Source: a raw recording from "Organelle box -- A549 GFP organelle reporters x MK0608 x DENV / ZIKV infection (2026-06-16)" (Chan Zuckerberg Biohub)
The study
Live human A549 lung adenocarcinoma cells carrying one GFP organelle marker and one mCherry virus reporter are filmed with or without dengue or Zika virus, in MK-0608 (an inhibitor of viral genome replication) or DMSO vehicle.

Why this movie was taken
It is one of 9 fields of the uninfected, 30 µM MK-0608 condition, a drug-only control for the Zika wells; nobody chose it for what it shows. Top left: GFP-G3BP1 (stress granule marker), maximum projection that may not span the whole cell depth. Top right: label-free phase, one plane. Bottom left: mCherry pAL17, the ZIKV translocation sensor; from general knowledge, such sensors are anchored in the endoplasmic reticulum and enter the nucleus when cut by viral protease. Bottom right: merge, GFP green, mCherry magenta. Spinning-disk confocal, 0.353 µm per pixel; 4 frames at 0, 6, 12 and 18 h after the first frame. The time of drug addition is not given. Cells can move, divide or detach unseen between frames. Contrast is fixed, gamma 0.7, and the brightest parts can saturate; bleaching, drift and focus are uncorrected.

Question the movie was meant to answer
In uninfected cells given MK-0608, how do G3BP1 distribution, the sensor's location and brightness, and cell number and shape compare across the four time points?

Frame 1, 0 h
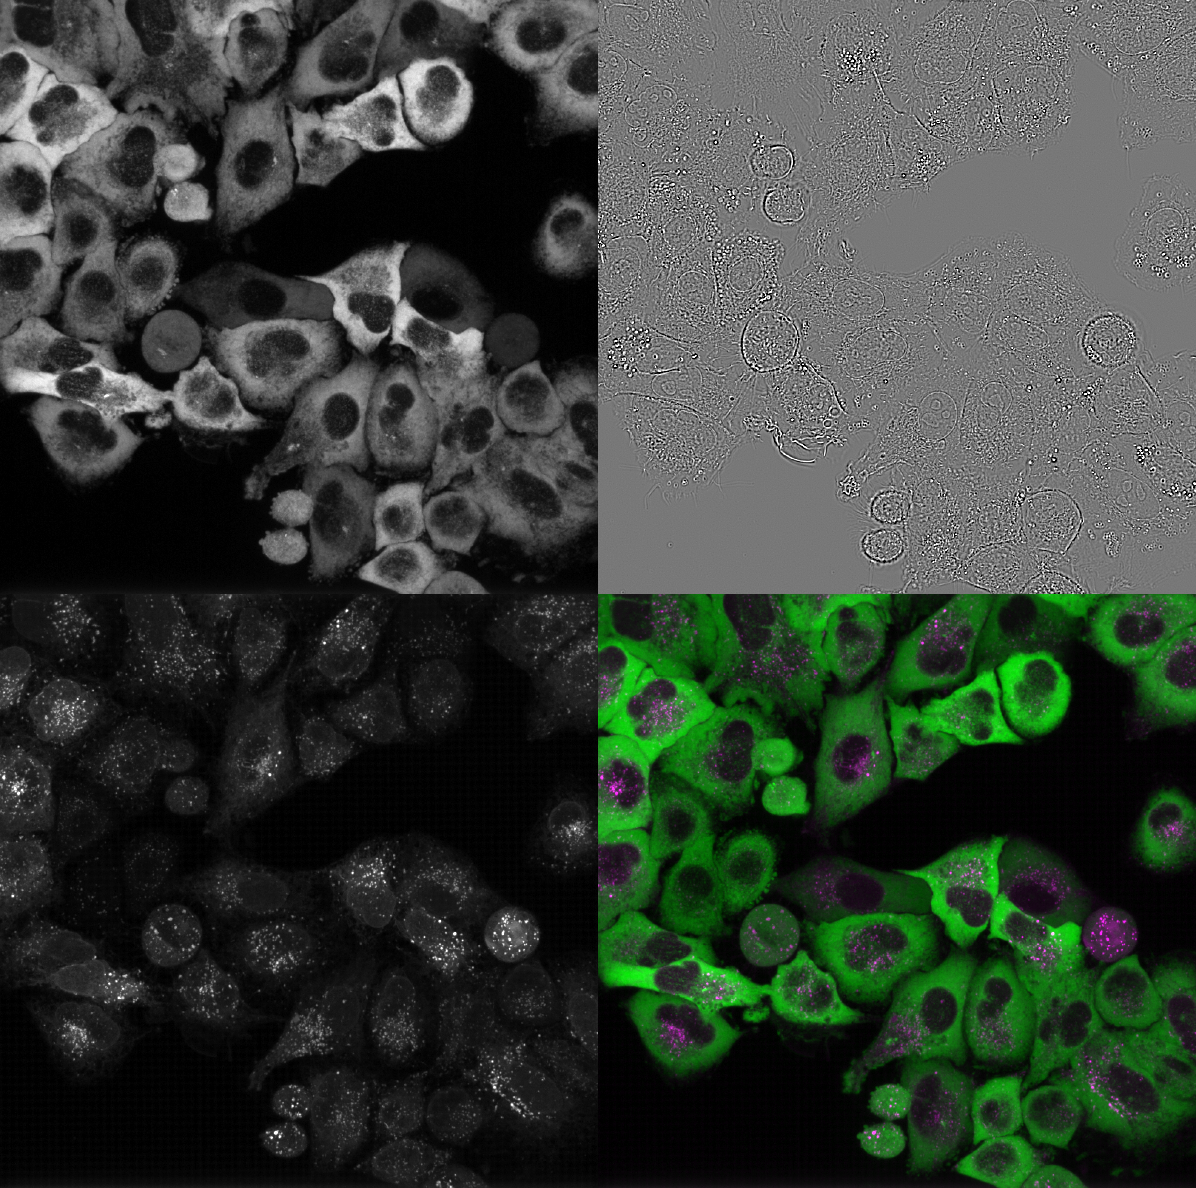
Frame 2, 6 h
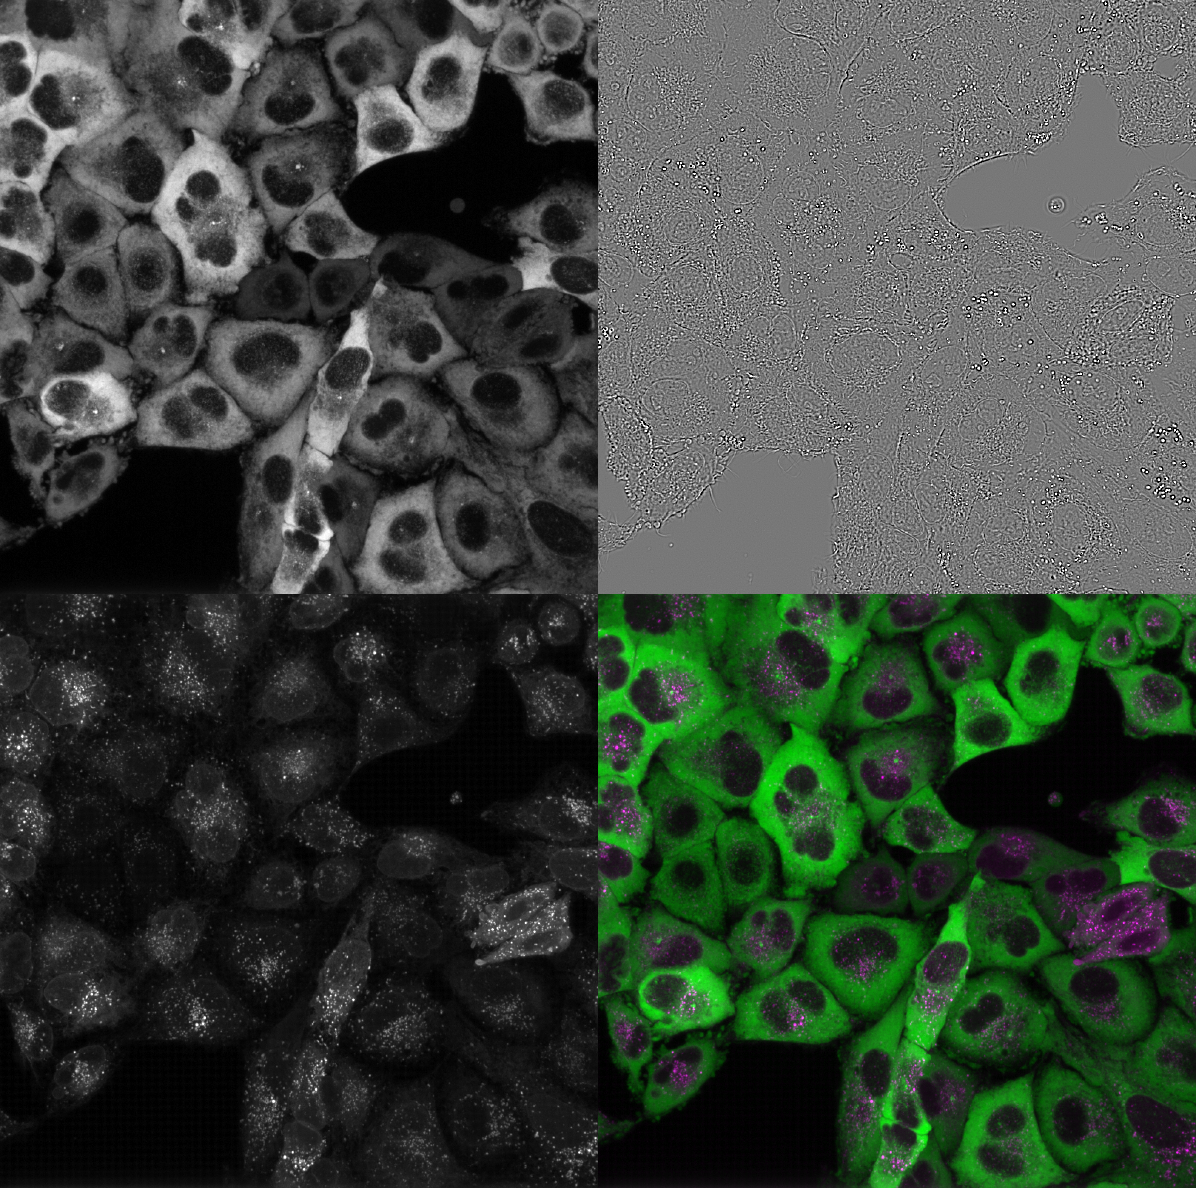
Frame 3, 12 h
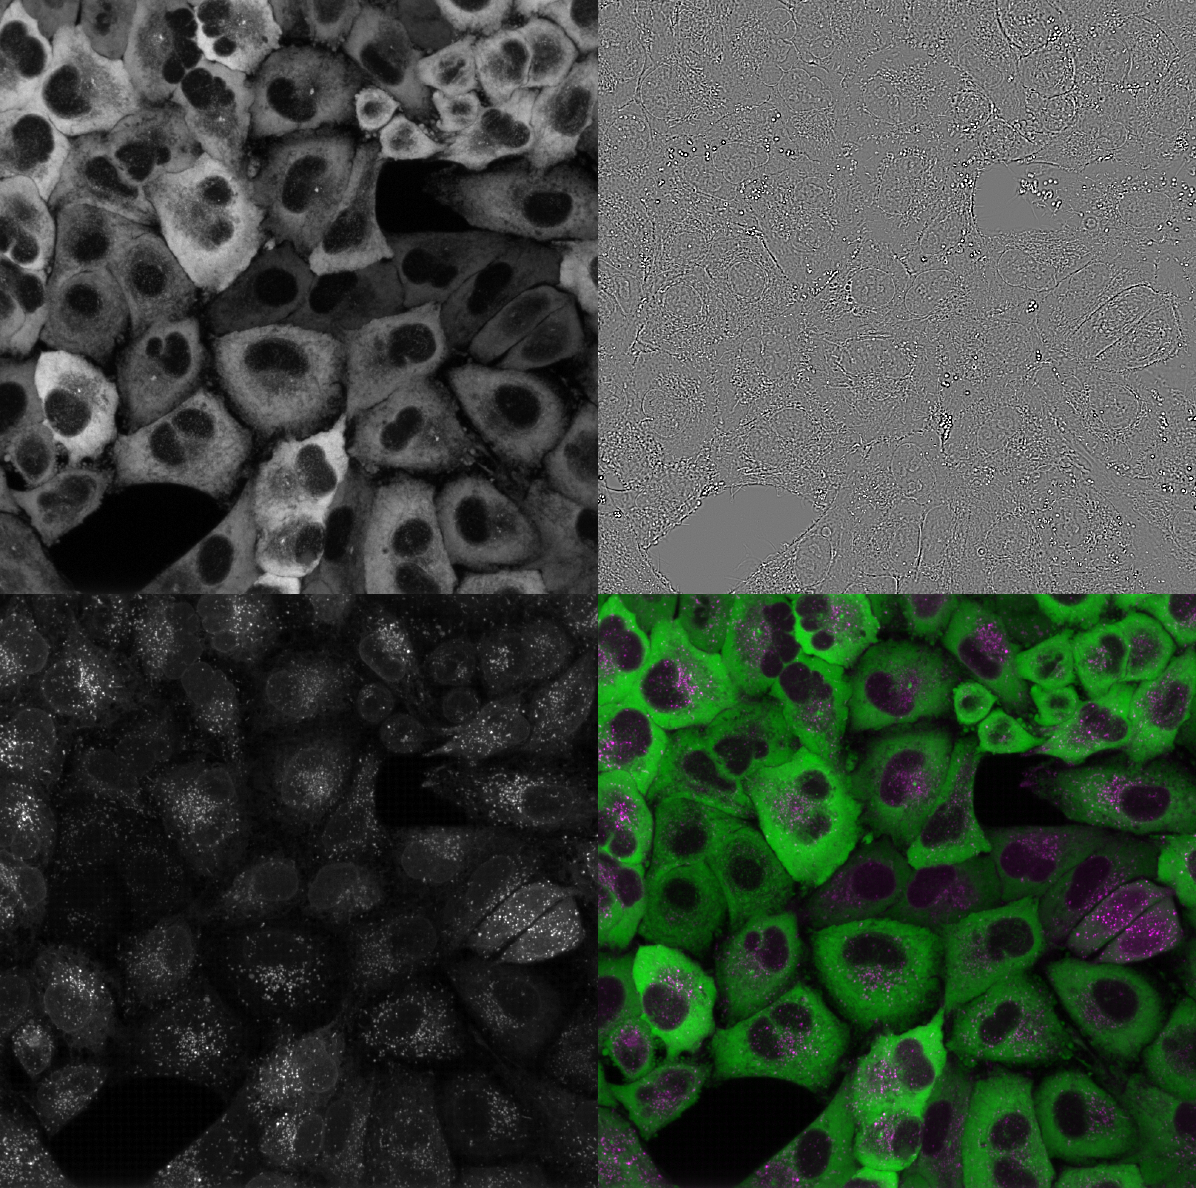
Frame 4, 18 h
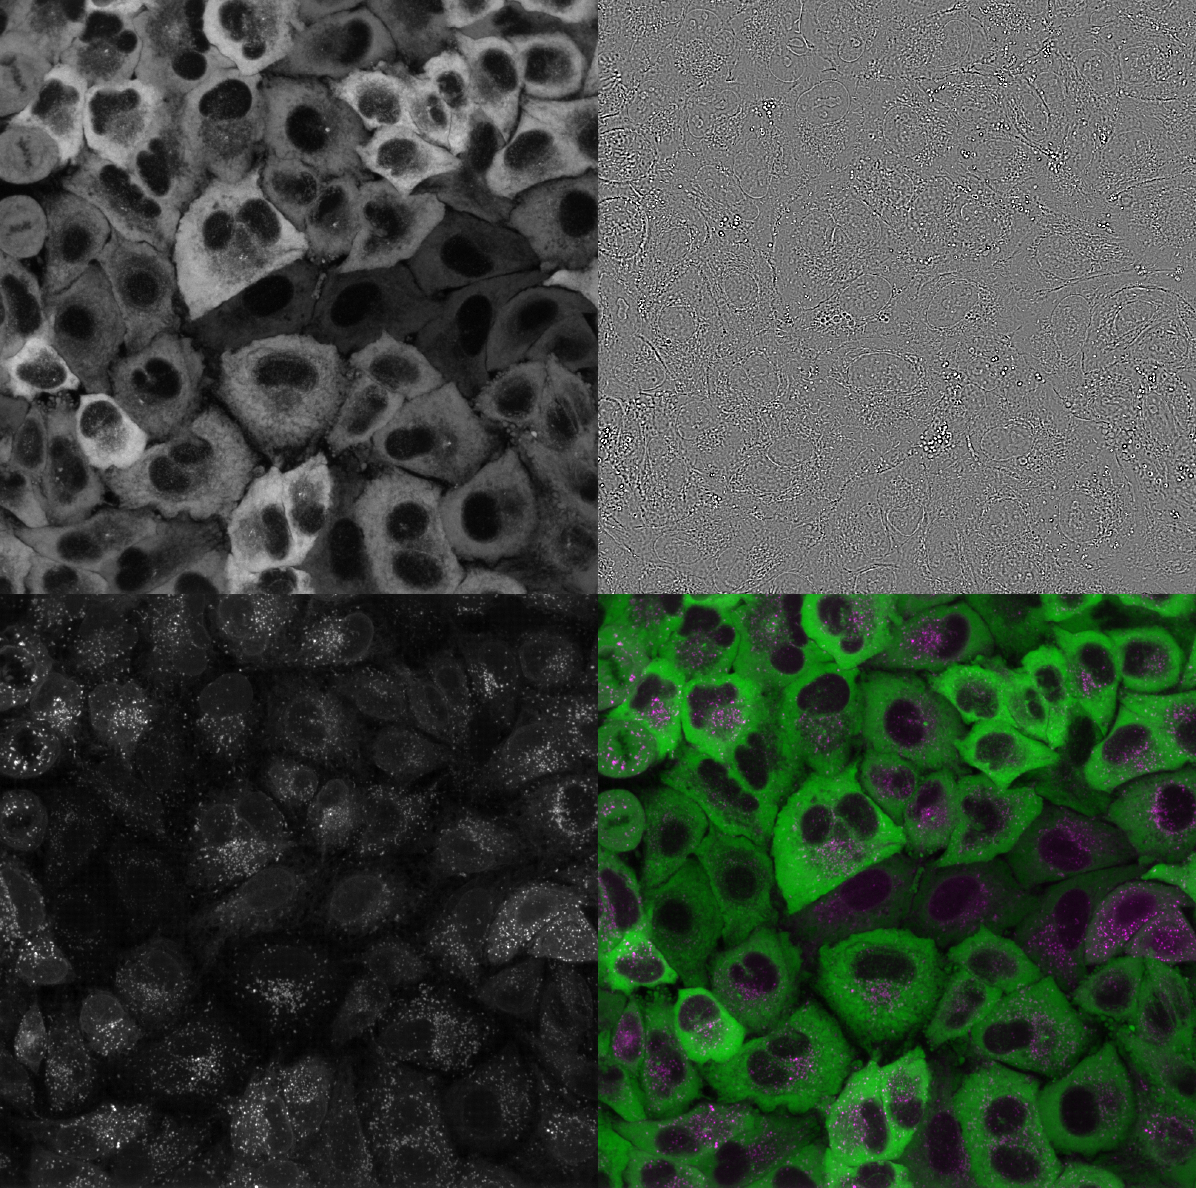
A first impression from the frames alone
Two apparently separate small cells are replaced in place by one persistent binucleate cell. Frames: at 0 h two compact cells, each with its own nucleus and a visible boundary, lie one above the other. At 6 h one cell outline with two nuclei occupies nearly the same position, and a two-nucleus cell is still there at 12 and 18 h. The notes discuss re-fusion only for another pair. Known: binucleate cells can arise by regression of the cleavage furrow or failed abscission, or by cell fusion. Inference: if the two small cells were recent sisters, late cytokinesis regression fits, and this would be one origin for the many multinucleate cells in this line. Migration of a binucleate cell into the site, or a boundary hidden by the projection, could look the same.

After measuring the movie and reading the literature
Two sister-like cells become one two-nucleus cell
In one uninfected, drug-treated field, two small neighbouring cells that look like fresh sisters are replaced within six hours by what appears to be a single cell with two nuclei; a division that failed to finish is the likeliest but unfilmed explanation, and one similar case was seen without the drug.

What could not be tested comes first: there are no z-slices, membrane or DNA label, and no frames between time points, so neither sisterhood nor joining is seen. The claim rests on one event, with one likely repeat in five other movies.

At 0 h two small bright cells sit one above the other at the lower right of the field, beside a dimmer third cell. At 6 h a single larger outline with two nuclei is in their place, and it stays through 18 h. The first reader's observation holds.

Is it the same material? The small cells have almost equal GFP-G3BP1 (386, 382) and differ from the third cell (222). Six hours later the binucleate cell is at 374 and the third at 198. Summed GFP rises 1.38-fold for the pair and 1.41-fold for the third cell. The masks are hand-drawn, the binucleate cell is clipped, a projected sum is not total protein, and the sum falls at 12-18 h. This is support, not proof.

Is it truly one cell? Short traces beside the nuclei have medians of 0.81-1.00 of the flanks at 6 and 12 h, while the real border with the third cell gives 0.42 and 0.51. At 18 h that control fails at 0.82. Against this, earlier straight profiles dipped to 0.37-0.47, perhaps by crossing a nucleus or vacuole. The projection could also hide a border: another bright pair in this field shows none at 12 h and a clear one at 18 h, and a pair in field_B_6_2 behaves similarly.

Were they separate at 0 h? The border is deep at both ends but shallow in the middle, which fits either tight contact or an unsealed division.

Does it need the drug? In vehicle field_A_6_7 a pair with a partial cleft at 0 h looks binucleate at 6-18 h, by eye. Rates were not counted, so a drug effect on frequency is untested.

Late cytokinesis failure is the best explanation, about 60%; a hidden border (18%), migration (13%), division of one cell without cytokinesis (5%) and true fusion (4%) remain. The wider idea that this explains the line's many multinucleate cells is not tested.

No paper accompanies the record. The process is known: in chrysotile-treated RPE-1 cells, daughters fuse after 7 h in cytokinesis (PMC4891019), and furrow regression makes v-Src cells binucleate (PMC5412395). What is left is a possible example in uninfected A549 reporter cells, useful mainly as a caution against blaming virus for binucleate cells. The archive's 3D stacks and membrane predictions could settle it.

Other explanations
1. Still two cells, border hidden by the maximum projection, overlap or down-sizing, about 18%. For: two such cases in this data (main-field bright pair, 12 then 18 h; field_B_6_2); a thin bright line between the nuclei at 12-18 h; some deep profile dips. Against: continuous cytoplasm beside the nuclei at 6 and 12 h where a real border is detected.
2. Replacement by another binucleate cell that migrated in, about 13%. For: 6 h gaps and a field that fills with cells. Against: position, GFP level and summed GFP match, though other cells share similar GFP levels.
3. One small cell left and the other divided without cytokinesis, about 5%. For: many multinucleate cells. Against: needs one cell's summed GFP to go from about 7.5 to 20.5, while the neighbour rises 1.41-fold.
4. True fusion of two separate cells, about 4%. For: the 0 h border is deep at both ends. Against: only the matched pair joins, while the touching third cell stays apart.
5. Drug effect (a cause, not an alternative geometry): no support; the one likely repeat is in vehicle. An effect on frequency is untested.

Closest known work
NEAREST: PMC4891019 (opened, passages only): time-lapse of RPE-1 and LC-HK2 cells treated with chrysotile; in RPE-1, two daughters with a midbody between them re-approach and fuse after 7 h in cytokinesis, giving one binucleate cell. Same: apparently separate daughters become one binucleate cell on an hours scale. Differs: asbestos fibres in the bridge, other lines, dense time-lapse that shows the event. Left as new: only a possible example in this A549 reporter line without fibres.
PMC5412395 (opened, passages only): review; v-Src-expressing cells become binucleate by furrow regression in time-lapse. Different trigger and cells.
PMC4910772 (opened, passages only): carbon nanotubes make MDA-435 cells binucleate through disturbed cytokinesis; 0% in untreated cells.
PMC6199859 (opened, passages only): staurosporine makes A549 cells polyploid and polynucleate. Same line; the passages do not show sisters re-joining.
PMC4862633 (opened, methods passage only): 7-deaza-2'-C-methyladenosine against Zika; nothing on cytokinesis in the passage returned.

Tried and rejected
Unmasked maximin path: paths leaked round through neighbours and seeds landed in wrong cells; discarded. Masked version: no valid control at 0 h (0.69 within single cells and across the border) or 18 h, weak at 6-12 h. Long straight profiles: inconsistent ratios, some against the reading (0.37-0.47) and real borders scoring 1.40-1.63; replaced by short traces perpendicular to the expected border, whose lines were chosen by hand to avoid the nuclei after seeing the earlier results. Phase panel too textured to resolve a border. The bright pair at the bottom centre of the main field was rejected as an example because it is two cells at 18 h. The DMSO four-cell cluster and the field_B_6_1 pair were left ambiguous. No systematic count of pair outcomes was made.

